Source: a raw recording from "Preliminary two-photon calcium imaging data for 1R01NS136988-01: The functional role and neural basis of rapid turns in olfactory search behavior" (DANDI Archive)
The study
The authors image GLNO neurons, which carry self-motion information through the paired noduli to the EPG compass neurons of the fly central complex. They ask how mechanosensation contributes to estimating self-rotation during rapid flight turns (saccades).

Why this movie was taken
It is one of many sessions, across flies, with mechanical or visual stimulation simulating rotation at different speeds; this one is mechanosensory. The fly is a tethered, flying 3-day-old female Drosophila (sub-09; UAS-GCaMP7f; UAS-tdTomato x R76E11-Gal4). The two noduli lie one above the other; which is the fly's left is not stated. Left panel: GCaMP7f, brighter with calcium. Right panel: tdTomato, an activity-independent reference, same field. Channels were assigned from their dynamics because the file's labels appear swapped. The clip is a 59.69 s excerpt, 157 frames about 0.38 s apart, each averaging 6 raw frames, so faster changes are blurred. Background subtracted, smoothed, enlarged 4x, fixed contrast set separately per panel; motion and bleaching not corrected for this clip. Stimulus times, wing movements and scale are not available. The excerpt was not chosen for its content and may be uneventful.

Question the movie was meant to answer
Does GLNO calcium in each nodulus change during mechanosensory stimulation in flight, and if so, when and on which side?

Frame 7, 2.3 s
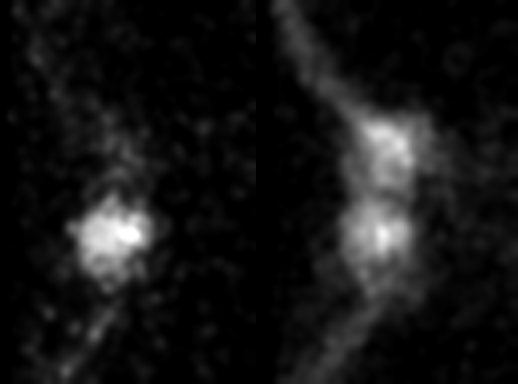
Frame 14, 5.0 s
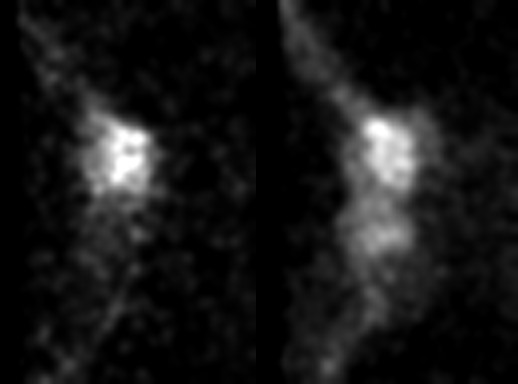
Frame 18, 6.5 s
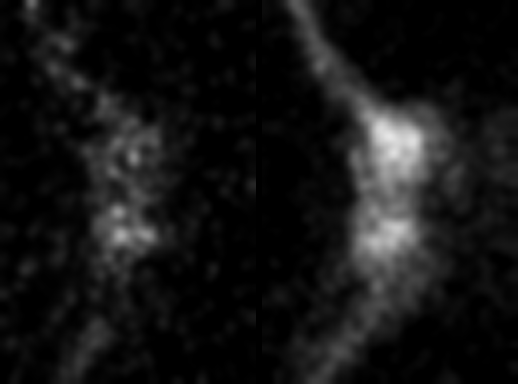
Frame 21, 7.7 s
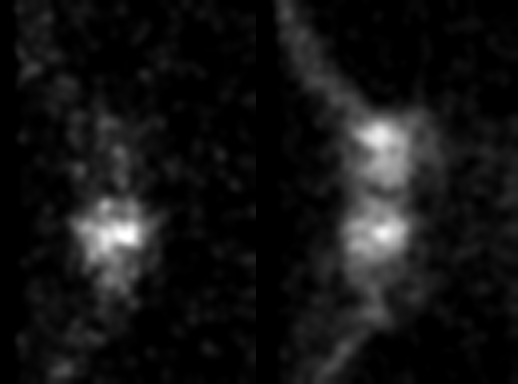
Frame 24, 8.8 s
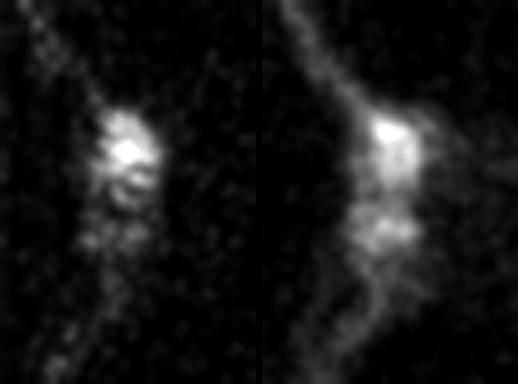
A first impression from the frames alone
Strong GLNO calcium episodes are nearly mutually exclusive between noduli. GCaMP7f repeatedly fills one arbor while the other stays dim (lower at 2.3, 21.4, 41.7 and 50.9 s; upper at 5.0, 16.8, 44.0 and 56.2 s), although tdTomato shows both arbors throughout. At no sampled time are both at full strength. Established wiring to PEN neurons makes an opponent rotation signal plausible. Its sensory or motor origin is unknown, and the large swings in a tethered fly could be imposed, self-generated or spontaneous.

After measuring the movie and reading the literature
Fly turn-signalling neurons alternate between two sides
In one tethered flying fly, the left and right groups of neurons thought to report turning to the brain's compass were never both strongly active in the same frame; five other flies show the same opposition, but four of them do sometimes have both sides active at once, and what drives the alternation was not tested.

What could not be tested comes first: the excerpt has no stimulus times, wing traces, or resting controls, so whether this alternation encodes rotation, and what drives it, is unknown.

What is seen is clear. In this fly, each nodulus brightens about fourfold in a dozen episodes a minute. In 0 of 157 frames do both exceed half of their range, where shifted traces give 4-26. Correlation is -0.66 raw and -0.61 corrected. Partial overlap occurs at switches (frames 23, 26, 90), compatible with one side's indicator decaying as the other rises. Both sides are quiet together in about 30 frames, so this is not a two-state switch.

Could the recording make it? The tdTomato panel shows both arbors throughout and varies 1.3-fold before any correction. Its small antiphase changes copy the GCaMP map (r 0.99), suggesting bleed-through. Well-separated ROIs and the steadiest frames keep the effect (-0.67, -0.72), and each entering tract follows its own nodulus. Further averaging does not change it, though events faster than 0.38 s are lost. Against this, the side difference correlates with lateral shift in three flies (-0.41 to -0.54); this could be bleed-through or real movement, and axial motion was not measured.

Antagonism repeats in five of five other flies, but strictness in only one of them, so two of six in all. In other3 both noduli are bright at frames 49, 98 and 129, and joint frames are no rarer than chance at the 50% threshold. Other5 has none for two thirds of its clip, then 12: a minute of strictness may not represent a fly. "Nearly mutually exclusive" describes this clip; graded antagonism describes the six flies.

A push-pull reading, in which the dim side falls below its quiet level, is only suggestive. All eight testable comparisons lean that way, five below p 0.05, none after correction.

The likeliest inference is an opponent turn signal. The nearest paper opened shows P-EN neurons, in the same noduli, flip-flopping with turns in walking flies. Another states that GLNO supply rotational velocity, mainly from motor signals, citing a preprint I could not open. What remains new is the flight setting, the cell type and the between-fly variation in exclusivity. Traces aligned by elapsed time do not show a shared schedule, although one pair (+0.35) nears its maximum and randomised stimuli would look the same. The full session with wing and stimulus traces would decide. This is an expected result: a new case of a known kind.

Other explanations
1. Motion swapping noduli in and out of focus (about 4%). For: side difference correlates with lateral shift (full y 0.62; tract-only x -0.54 in main, -0.51 other2, -0.41 other3). Against: near zero in other5 (-0.04), where antagonism is strongest; steady frames keep it; tdTomato varies only 1.3x; four-fold change in one arbor. The shift could be bleed-through, turning or imposed movement. Axial motion was not measured.
2. Projection, averaging, excerpting or ROI choice creating it (about 2%). A single plane, no projection. The clip is 942 of 2275 raw frames, 6 averaged. Averaging 2-4x more leaves r at -0.62 to -0.66 and 0 or 1 joint frames, so averaging is not making the antagonism; but sub-0.38 s co-activation cannot be excluded. It holds in every third of the clip, yet other5 has 0, 0 and 12 joint frames by thirds, so one minute can look strict by luck: exclusivity outside this excerpt is unknown. Mixing of light would give positive correlation.
3. Imposed left/right stimulus (about 35%). No shared time course: main against others at matched elapsed time r -0.17 to +0.35. Note +0.35 (other6) is close to that pair's any-lag maximum of 0.37; randomised order would hide a schedule.
4. Self-generated turns, motor or reafferent (about 45%): irregular timing, and published motor dominance in the fly. Untested.
5. Spontaneous mutual inhibition unrelated to rotation (about 14%): not excluded.
Rivals 3 and 4 are sources of the turn signal, not alternatives to it.

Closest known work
Nearest opened: PMC5440168. P-EN calcium in the two noduli of walking flies shows "an apparent flip-flopping of activity between the two noduli"; the difference correlates with angular velocity (R 0.65, 10 flies); the text points to Fig 2C. Same: noduli, left-right alternation. Differs: postsynaptic cell type, walking in darkness, behaviour measured.
PMC11703117 (opened): states GLNO are a source of rotational velocity to P-EN, mainly from motor signals, citing Hulse et al. 2023 bioRxiv. That preprint was not found or opened and may already show left-right GLNO opposition.
PMC9477501 (passages): GLNO contacts PEN. PMC6283239 (passages): R76E11 cell anatomy. PMC6150698 (passages): 76E11 = GL-N1, two per hemisphere.
Left as new: GLNO antagonism in tethered flight, in six flies, with exclusivity varying between flies. Not found in print in 10 searches.

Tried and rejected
Frame-wise push-pull tests gave p as low as 1.5e-5 but ignore autocorrelation and own decay; the run-level test weakened them to 5 of 8 below 0.05, none after correction. Even frame-wise, other3 was null (0.56, 0.91). Automatic PC1 boundary failed in other3 and other6, replaced by the anatomical gap. Checks stopped partway with script errors. Bleed-corrected tdTomato correlation is inconsistent: +0.52 main, -0.07 other2, +0.24 other4, +0.86 other5, so residual common motion or bleaching remains. In other4 the upper side is nearly always high (107 frames above 60%). Registration shifts may be contaminated by bleed-through. A red-channel constant mistyped in a check for other6 affects only scaling, not the reported correlations.

